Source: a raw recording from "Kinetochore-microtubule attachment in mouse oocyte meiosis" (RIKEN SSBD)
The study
The authors ask how attachments between kinetochores and spindle microtubules are regulated in space and time during meiosis I in mouse oocytes, and what Aurora B/C kinases and PP2A phosphatase do in this.

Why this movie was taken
It is one of several recordings of oocytes expressing different PP2A regulatory subunits (B55, B56, PR72), each fused to three mEGFPs, and nobody chose it for what it shows. Here the fusion is B55, according to the folder name. Left panel: fluorescence, a maximum projection of 17 confocal planes 1.5 µm apart; green is the B55 fusion, magenta is H2B-mCherry (chromosomes). Right panel: transmitted light, middle plane only. No drug treatment is stated. 57 frames, about 15 min apart, 0 to 839.2 min; the stage at the first frame is not recorded. Field 30 µm, 0.068 µm per pixel. Limits: projection overlays depths; kinetochores and microtubules have no marker of their own; images are smoothed, gamma 0.8, with fixed contrast per channel, so a weak channel can show mostly background; bleaching is uncorrected. Whole-field jumps are probably the microscope re-centring on the chromosomes.

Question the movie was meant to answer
Where is the B55 fusion in the oocyte relative to the chromosomes, and does this change over time?

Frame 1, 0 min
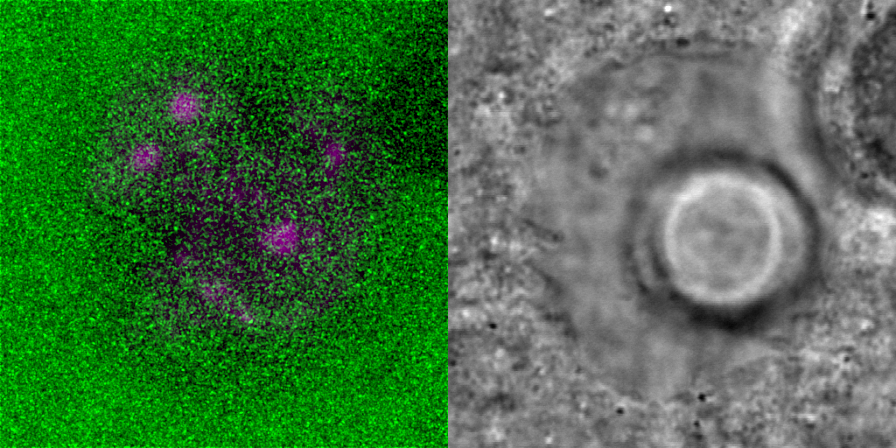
This mouse oocyte is still in prophase I arrest, or only just leaving it: its large nucleus, the germinal vesicle, is intact, about 20-23 µm across, with a prominent round nucleolus. Normally Cdk1 activation breaks down the nuclear envelope, the chromosomes condense as bivalents, and a spindle without centrosomes assembles around them. From other work, Aurora B/C destabilises kinetochore-microtubule attachments by phosphorylating kinetochore proteins, while PP2A opposes it. PP2A's regulatory subunits direct the phosphatase to its substrates, so this recording asks whether B55 concentrates near chromosomes and whether that changes through meiosis.

For now the nuclear envelope keeps the two compartments apart. The B55 fusion fills the cytoplasm, and its signal over the middle of the nucleus is only about a quarter to a third as strong; the weak speckle there may be cytoplasm above and below it in the projection, or noise. H2B-mCherry marks a few chromatin clumps against a fainter nuclear haze, with no individual bivalents resolved and no clear chromatin ring around the nucleolus. B55 is not enriched at these clumps. The nuclear border looks uneven, with dark folds on the side away from the nucleolus, which might be early wrinkling before breakdown, but a single frame cannot show that. B55 also drops off over a dark, round granular body lying against the nucleus, possibly an oil droplet left by microinjection, which holds no cytoplasm and shades what lies behind it.

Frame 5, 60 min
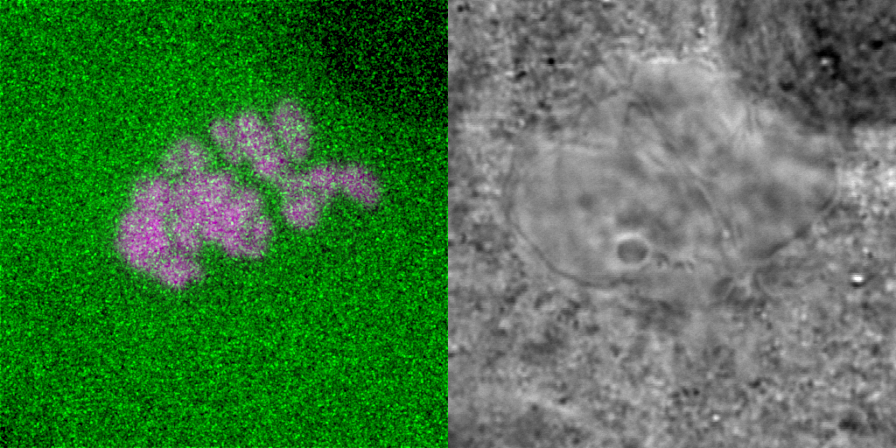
The oocyte has left prophase arrest and undergone germinal vesicle breakdown, presumably driven by Cdk1. At 15 min the envelope still held most B55 out, with the nuclear core at about 40% of the surrounding cytoplasm; by 30 min the core had risen to about three quarters, and by 45 min B55 was even across the former nucleus, so the permeability barrier failed at some point between 15 and 30 min. PP2A-B55 with three mEGFPs is probably too large for intact pores, so this reads as mixing, not recruitment. The nucleolus disassembled in parallel, shrinking from about 8-9 to 6 µm by 30 min and then disappearing; the 2 µm sphere now visible may be a remnant or a vesicle.

Chromatin condensed from diffuse clumps, with a loose ring at 30 min, into rounded bodies, probably bivalents, gathered in an irregular group with no metaphase plate. A clear zone still excludes organelles, and its curved lines may be envelope remnants. B55 shows no convincing enrichment at the chromosomes, so kinetochore access need not mean concentration there.

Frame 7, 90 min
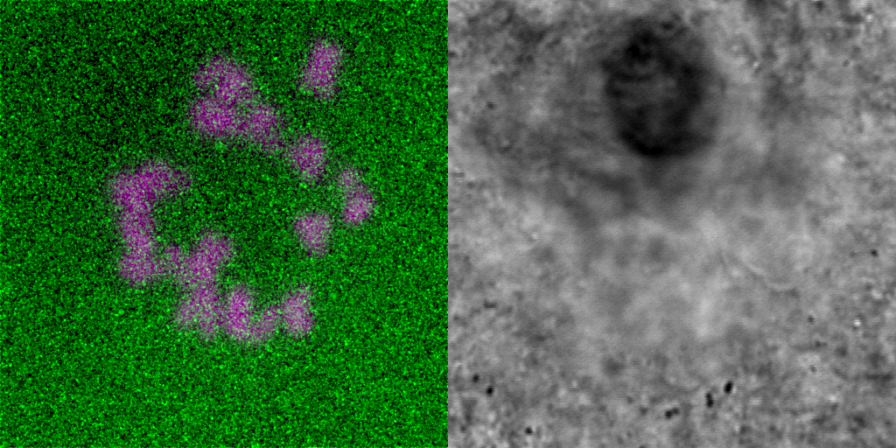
The bivalents have moved apart, from a crowded group into an open, uneven ring about 18-20 µm across, consistent with early prometaphase. They first parted into two loose groups by 75 min, then the larger cluster opened within the next 15 min. In other mouse oocytes, microtubules form a ball without poles after envelope breakdown and push chromosomes to its surface, which later leads to a ring-shaped prometaphase belt. A similar force probably acts here, but microtubules are unlabelled, and a change in viewing angle could also help open the ring. Individual bodies are easier to separate, but stable attachments cannot be inferred.

B55 remains diffuse, with no enrichment at chromosomes. Its dimmer signal inside the ring could reflect exclusion by a microtubule mass, but the dark granular body now overlies part of the group and probably shades it. That also makes shading a likely cause of the earlier B55-poor area. The clear zone's outline has largely faded, leaving a short curved line, perhaps envelope residue.

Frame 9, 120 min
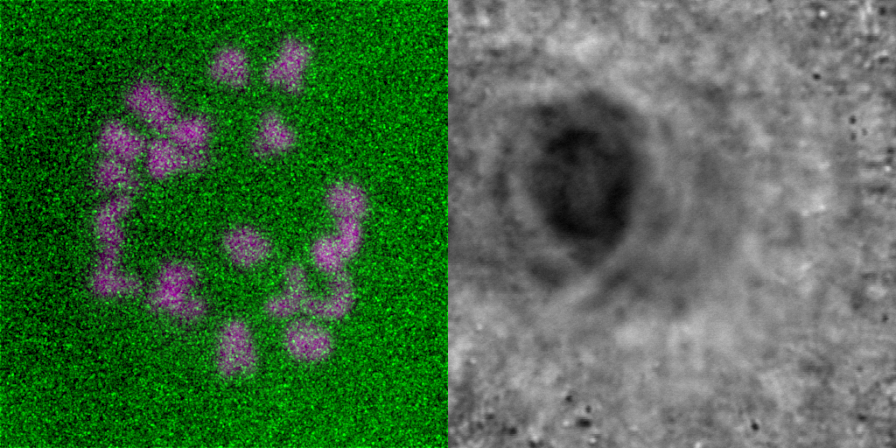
The bivalents keep spreading during prometaphase, and their clumps are breaking into individual bodies. By 105 min the crowded clusters had loosened. By 120 min roughly 18-20 bodies can be told apart, close to the 20 bivalents of a mouse oocyte, in an incomplete oval about 18 by 23 µm, only slightly longer than before. The early opening has therefore slowed, and most of the change is now spacing between neighbours. Outward pushing by a growing microtubule ball, along with further condensation, would explain this. One bivalent has lain inside the oval since 105 min; it may be near the top or bottom of a ball-like surface, so the chromosomes need not form a flat belt. No metaphase plate has formed.

B55 stays diffuse, without enrichment at any bivalent, even now that they are well separated. The dark granular body shifted by several micrometres relative to the chromosomes, yet the oval's interior still looks somewhat dim, which keeps weak exclusion by microtubules possible; shading remains a confounder on the side it covers.

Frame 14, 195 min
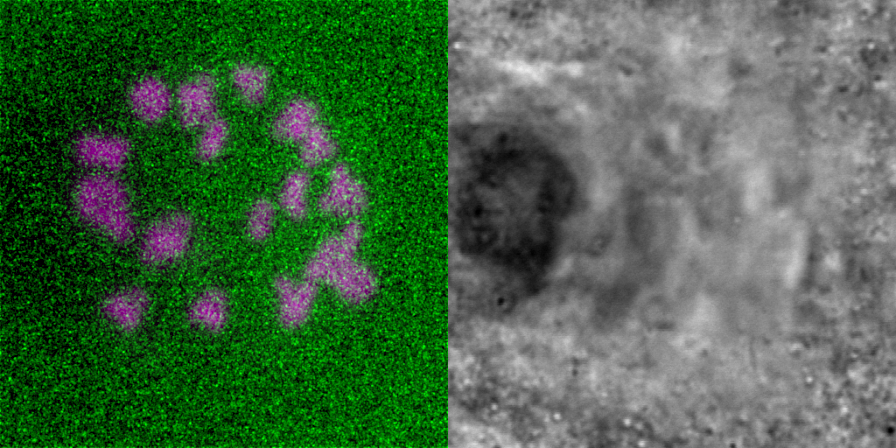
The oocyte is still in prometaphase, and its bivalents are rearranging around a ring rather than congressing to a plate. Up to 165 min they moved outward: the one that lay well inside joined the rim, leaving a ring about 21 µm across around an almost empty centre of about 11 µm. Chromosomes around the equator of a microtubule ball, viewed nearly end-on, would look like this, so a prometaphase belt is plausible.

Between 165 and 180 min several clusters broke up and a few bivalents again lay inside the ring, without any loss of its overall size. The group then contracted in the next 15 min, from about 23 by 21 to 21 by 19 µm, its fastest change in size since the ring opened. Bivalents may be starting to move inward, or the ball may have turned, and projection cannot separate these.

B55 still shows no enrichment at bivalents. Its dimmest region followed the granular body toward one side of the ring, strengthening the case for shading; the remaining dimness inside is weak and uneven, so exclusion by microtubules stays unproven.

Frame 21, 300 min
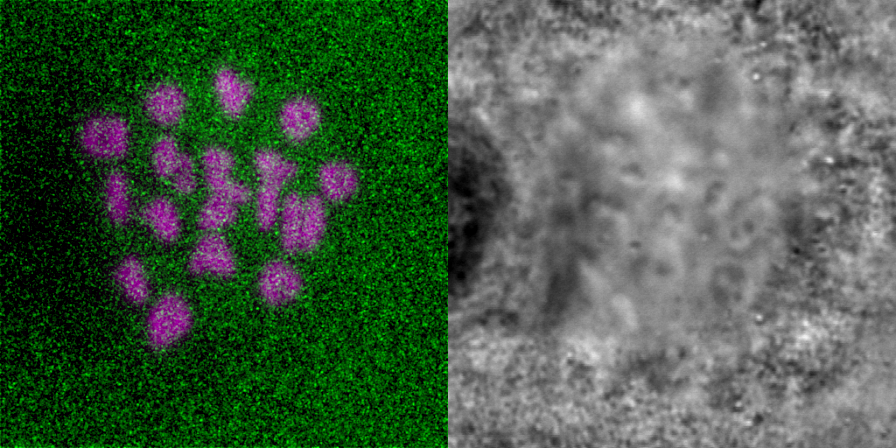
The bivalents have moved from the prometaphase ring into its interior, probably congressing to a metaphase plate seen face-on, along the spindle axis. The centre filled fastest between 210 and 240 min, first with a short row of three bodies and then with many more. From 270 to 300 min they mostly shuffled among near neighbours. The rim drew in more modestly at the same time, from about 21 by 19 to 19 by 17.5 µm, so the belt both filled and contracted. Several faint bodies in the single transmitted-light plane coincide with bivalents, suggesting similar depths, as in a disc. Their round, organelle-poor surroundings also fit a spindle seen end-on. A turned microtubule ball remains possible, because the projection hides depth. In other mouse oocytes, microtubules are sorted into a bipolar array and chromosomes collect at the rim of the future equator before aligning across it (PMC12457643); whether these attachments are stable or bioriented cannot be seen.

B55 still shows no enrichment on the bivalents or between them. As the granular body drifted outward, the dimmest region retreated to that side of the group, as shading predicts.

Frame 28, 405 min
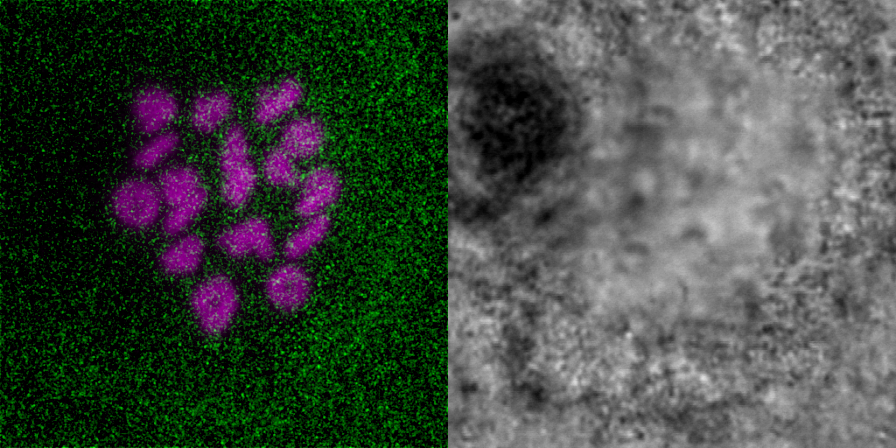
The oocyte remains in meiosis I before anaphase: its bivalents stay in a filled disc, and no set of homologs has separated. The disc stayed about 17-18 µm across until 360 min while neighbours exchanged small distances; between 330 and 360 min several rim bivalents shifted the same way around it, as if part of the group turned. It kept tightening in small steps, one of them between 360 and 375 min, until the area it spans had fallen by about a fifth since 300 min. In the last 15 min it narrowed mainly along one axis, to about 15 by 17.5 µm, as outlying bivalents beside the granular body drew in. Stronger alignment by microtubules, probably along with a tilting spindle, could cause this; projection cannot tell them apart. Delay before anaphase would normally leave time for attachment correction, but attachments are unseen.

B55 remains unenriched at bivalents. Its signal falls field-wide, plausibly through bleaching, and most on the side where the granular body moved back toward the chromosomes. That return of dimness with the body further supports shading over local loss of B55.

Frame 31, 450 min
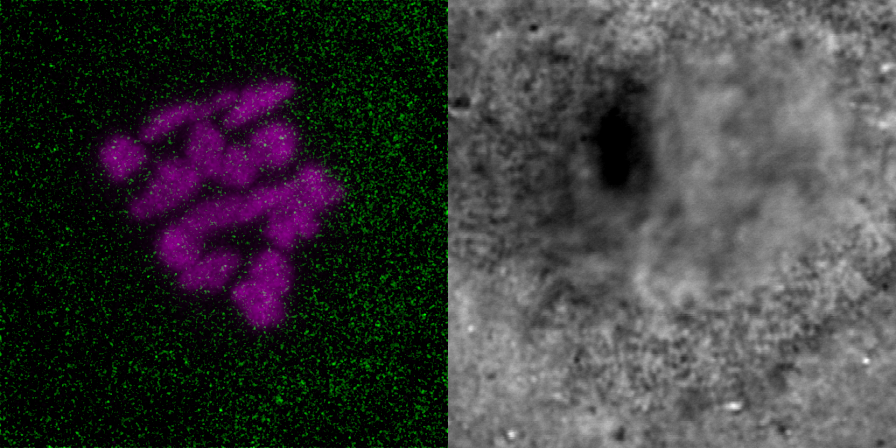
The bivalents have changed from compact bodies into elongated, partly merged ones, which fits either the start of homolog separation or a tilting spindle. Up to 420 min the disc barely changed. By 435 min neighbours had shifted and one bivalent lay apart at the rim, and between 435 and 450 min the shapes changed abruptly. Several bodies now stretch roughly parallel, the longest reaching 10-11 µm, though these may be neighbours overlapping. In anaphase I, separase cleaves arm cohesin and homologs move apart along the spindle; seen obliquely, that would stretch bivalents in one direction. A disc turning toward side view would do the same. The group remains about 16 µm across with no two separate sets, so anaphase is not established.

B55 shows no enrichment as this happens. Its signal has fallen further, and the H2B signal is softer and dimmer. The granular body, now a small dense core, has moved over the chromosome group, so shading and scatter probably contribute to both and to the apparent merging.

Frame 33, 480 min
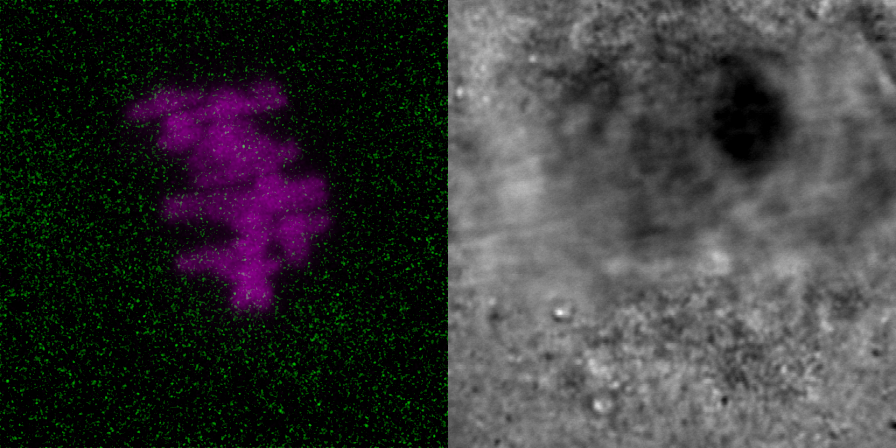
The spindle has probably turned toward side view, so the bivalents now look like a metaphase plate seen obliquely or edge-on. The group kept its length of about 15-16 µm while narrowing across it, slightly by 465 min and further by 480 min, into a slanted band. A disc turning on edge would narrow this way, whereas anaphase should widen the group along the spindle axis. This favours tilting over the homolog separation considered at 450 min, and no gap divides two sets, although the very onset of anaphase cannot be excluded.

Many bivalents stretch roughly parallel across the band, with several ends projecting, as expected if microtubules pull homologs toward opposite poles. Faint streaks in the organelle-poor zone run roughly the same way and may be spindle fibres. Overlap in projection still exaggerates merging, and kinetochore attachment remains unseen.

B55 stays faint and unenriched along the bivalents. The granular body crossed to the other side of the group, and B55's dimmest side changed with it, again fitting shading.

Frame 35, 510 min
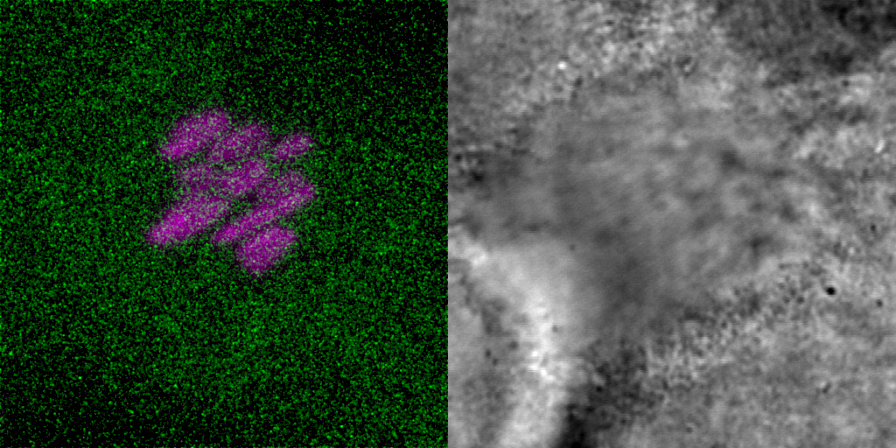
The oocyte has probably gone through anaphase I: its homologs began to part by 495 min, and only one compact set is left in view at 510 min. Between 480 and 495 min the group stretched along the direction its bivalents point, from about 11 to 17 µm, while narrowing across it from about 15 to 13 µm. Separase cleaving arm cohesin, with microtubules drawing homologs apart along the spindle, would do this, although further tilting could add to the lengthening. By 510 min the chromosomes form a group of only about 12 by 11 µm, with elongated, mostly parallel bodies, and cover about 78 µm² against 153 µm² before. A sister B55 oocyte that visibly separated its homologs lost half its chromosome area in the same way.

The field also jumped, and the other set is not in view, probably lying outside the field or the imaged depth, so segregation is inferred, not seen; compaction could account for part of the loss. About 8 h after envelope breakdown, anaphase I would be on time.

B55 brightens field-wide as the granular body leaves, so shading, not just bleaching or loss of protein, caused part of its earlier fall. It still shows no clear enrichment on the chromosomes.

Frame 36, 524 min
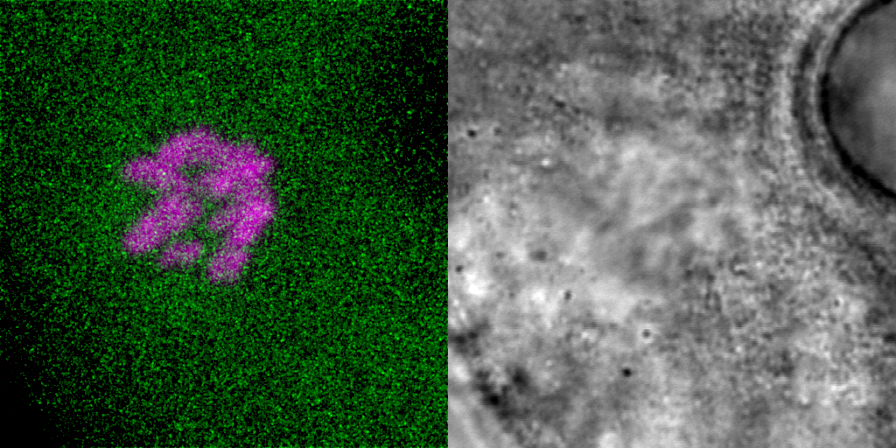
The oocyte now holds its chromosomes in a compact, incomplete ring about 10-11 µm across with a small gap inside, whereas at 510 min they lay in oblique parallel rows. Several bodies have merged in projection, though a few on one side remain elongated. One homolog set late in anaphase I or in telophase I, seen more nearly along the spindle axis, would look like this: as the set nears its pole, its chromosomes crowd together. The group now covers about 70 µm², a little less than at 510 min and under half of the area before division. A tight metaphase I plate remains possible, because only one group is visible; the second set could lie behind it or out of range.

B55 looks brighter across the cytoplasm, including between chromosomes, without enrichment on them. It drops off over a smooth round body, probably the earlier granular body at a sharper focus and perhaps an injected oil droplet, and beyond a curved margin about 10 µm from the chromosomes, probably the oocyte's edge. These dark areas suggest that the diffuse signal is largely real cytoplasmic B55.

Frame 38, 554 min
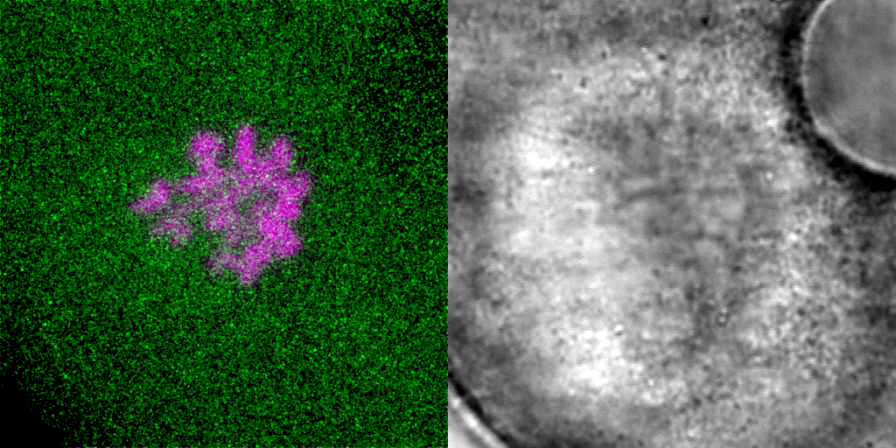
The chromosomes remain in one group and are rearranging within it: the incomplete ring has become a rosette, its arms projecting outward around a crowded centre. By 539 min the ring's gap had filled, short arms lined the rim, and the group was at its most compact, about 61 µm². By 554 min the arms were longer and better separated, and the group had loosened slightly, from about 10.5 by 9.5 to 12 by 11 µm. A homolog set in telophase I, seen along the spindle axis, would look like this: mouse centromeres sit near the chromosome ends, so they gather at the pole while the arms splay outward. Other mouse oocytes stay compact for over an hour here, completing meiosis I and passing through a brief interkinesis (PMC6680117). A tight metaphase I plate is less likely but not excluded, since no polar body has been seen.

The rounded, organelle-poor zone around them fits a spindle seen end-on. The group stays more than 10 µm from the oocyte's visible edge, so it is not closing on that stretch of cortex.

B55 stays diffuse. A broad brightening now surrounds the chromosomes and peaks on their cortical side, well above the rest of the cytoplasm, but it does not trace them.

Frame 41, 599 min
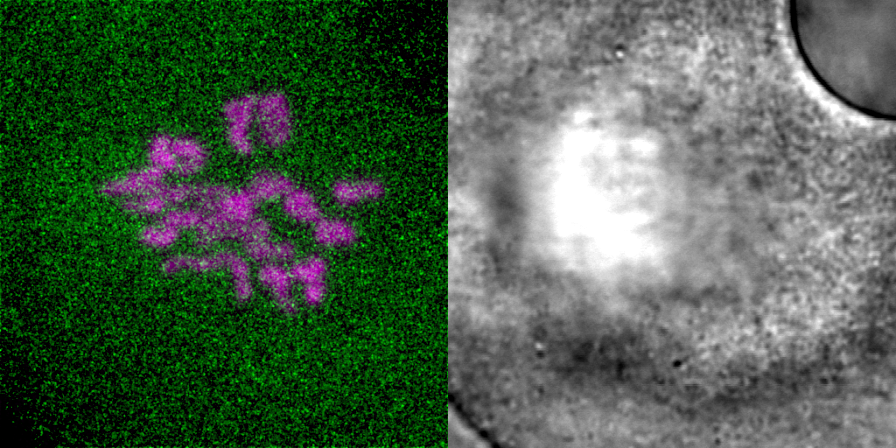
The oocyte's chromosomes have lost their compact arrangement and scattered, probably because a second spindle is assembling in prometaphase II. Up to 584 min the group only lengthened along one axis, from about 11 to 13.5 µm, while small gaps opened inside it. The main change came in the last 15 min, when it spread to about 19 by 14.5 µm, with most of the gain along the other axis. Rod pairs and short bent bodies now separate from a crowded middle, and two parallel rods lie apart at the rim, as expected of dyads, each a pair of sister chromatids. Prometaphase II normally begins with such individualised chromosomes, 80 min or so after anaphase I onset (PMC6680117), and this scatter comes roughly 100 min after the homologs began to part. A sister oocyte scattered its chromosomes in the same way after a visible anaphase I. Bivalents losing alignment in a delayed meiosis I would be the alternative, and no polar body is in view to exclude it.

B55 fills the spaces between chromosomes without enrichment on them. It is brighter near one side of the group, roughly where transmitted light is also stronger, so optics may contribute.

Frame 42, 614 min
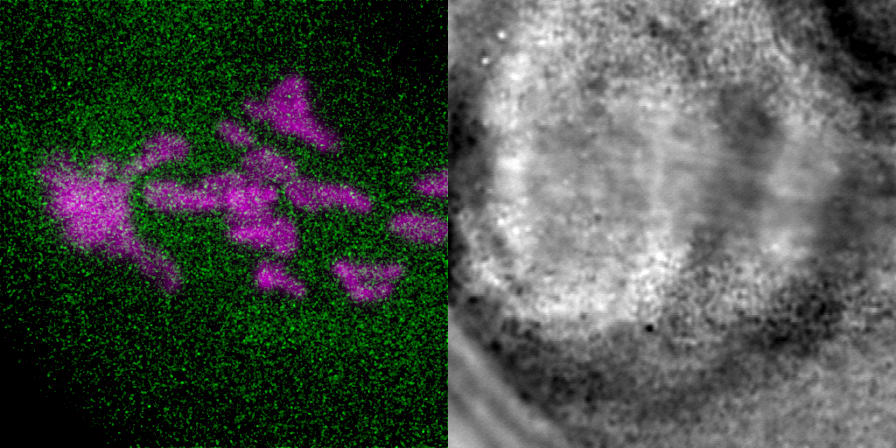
The oocyte's chromosomes are now widely dispersed, and a second mass of chromatin has probably come into view beside them: the homolog set discarded at anaphase I. Within 15 min the chromosomes and this mass together spread from about 19 µm to at least 27 µm along one axis, with some bodies cut off by the field, while staying about 15 µm wide. One dense cluster, about 6-7 µm wide, lies at the end nearest the oocyte's edge, while others trail through the middle and toward the opposite end. Total H2B signal rises by about a third over 599 min, which scattering alone would not do; chromatin entering the imaged depth would. Many bodies lie elongated along the axis, and faint parallel streaks in the organelle-poor zone suggest spindle fibres running the same way.

Dyads still congressing in prometaphase II, next to a first set bound for the polar body, fit this best. Anaphase I only now, with lagging chromosomes, is less likely, because the group had already lost half its chromosome area.

B55 remains diffuse and is dimmer on the scattered chromosomes than between them. The cluster is about 15% brighter in B55 than its surroundings, but it lies where B55 is broadly brighter, so recruitment is not established.

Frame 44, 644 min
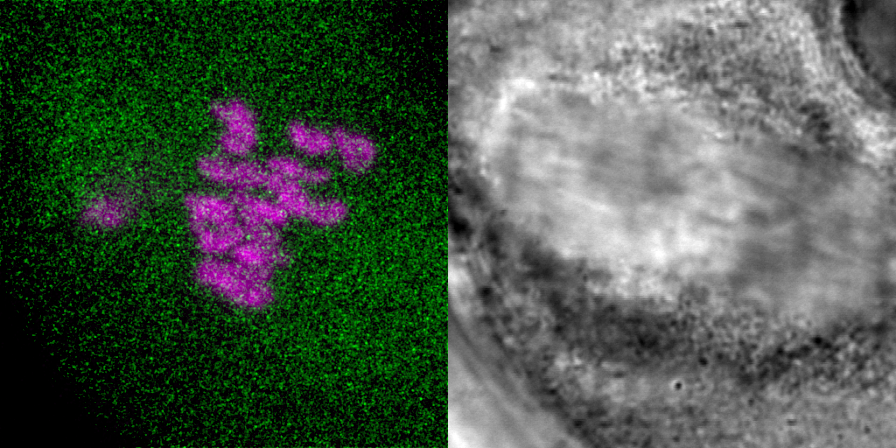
The oocyte is gathering its retained chromosomes into a loose plate across what looks like a side-on spindle, probably on the way to metaphase II. By 629 min they had contracted into a group about 13 by 14.5 µm, and by 644 min its bodies were packed closer, several lying along the spindle. The organelle-poor zone now stretches beyond 25 µm, with fine streaks running lengthwise, probably microtubules. In other mouse oocytes congression in meiosis II takes about an hour, far less than in meiosis I (PMC6680117), and this speed fits.

The dense cluster rounded up about 5 µm clear of the plate at 629 min, near one spindle end, then faded to a small body, without any bodies being seen to pass between them. Total H2B fell back to its level before the cluster appeared, as if the cluster were leaving the imaged depth. A set discarded at anaphase I would behave like this, though no polar body boundary shows; misaligned bivalents rejoining the plate remain a weaker alternative.

B55 remains unenriched on the plate. At 629 min it is brighter over the rounded cluster than around it, and at 644 min a broad brightening persists near that spindle end without the cluster's outline, so neither a chromatin nor a pole association is proven.

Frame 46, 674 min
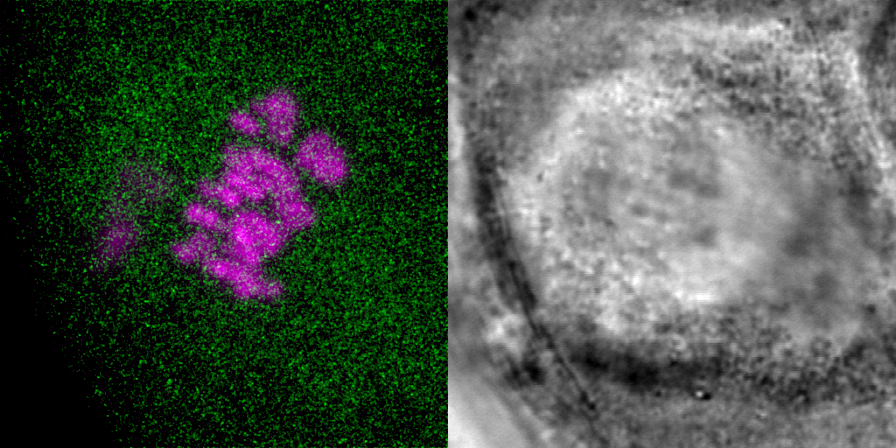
The oocyte still keeps most of its chromosomes in one crowded plate, probably nearing metaphase II, while a smaller faint set stays apart near the spindle's cortical end. The main group tightened across from about 13 to 10 µm while its length held near 14 µm, mostly by 659 min, as rim bodies drew closer. No new division of this group is visible.

The faint set has broadened into two hazy patches spanning about 7 µm, roughly parallel to the plate and just inside a curved double line, probably the oocyte's edge. The plate is also nearer that edge. Its place and blur fit the set discarded at anaphase I, lying largely outside the imaged depth; a sister oocyte showed a similar hazy set beside its new plate. Misaligned chromosomes at one pole are harder to reconcile with its persistence, but no membrane separates it visibly from the egg. The organelle-poor zone now looks rounder, with fewer streaks, so the spindle may be tilting.

B55 remains unenriched on either set. The broad brightening on the cortical side of the plate persists but has not sharpened into a pole.

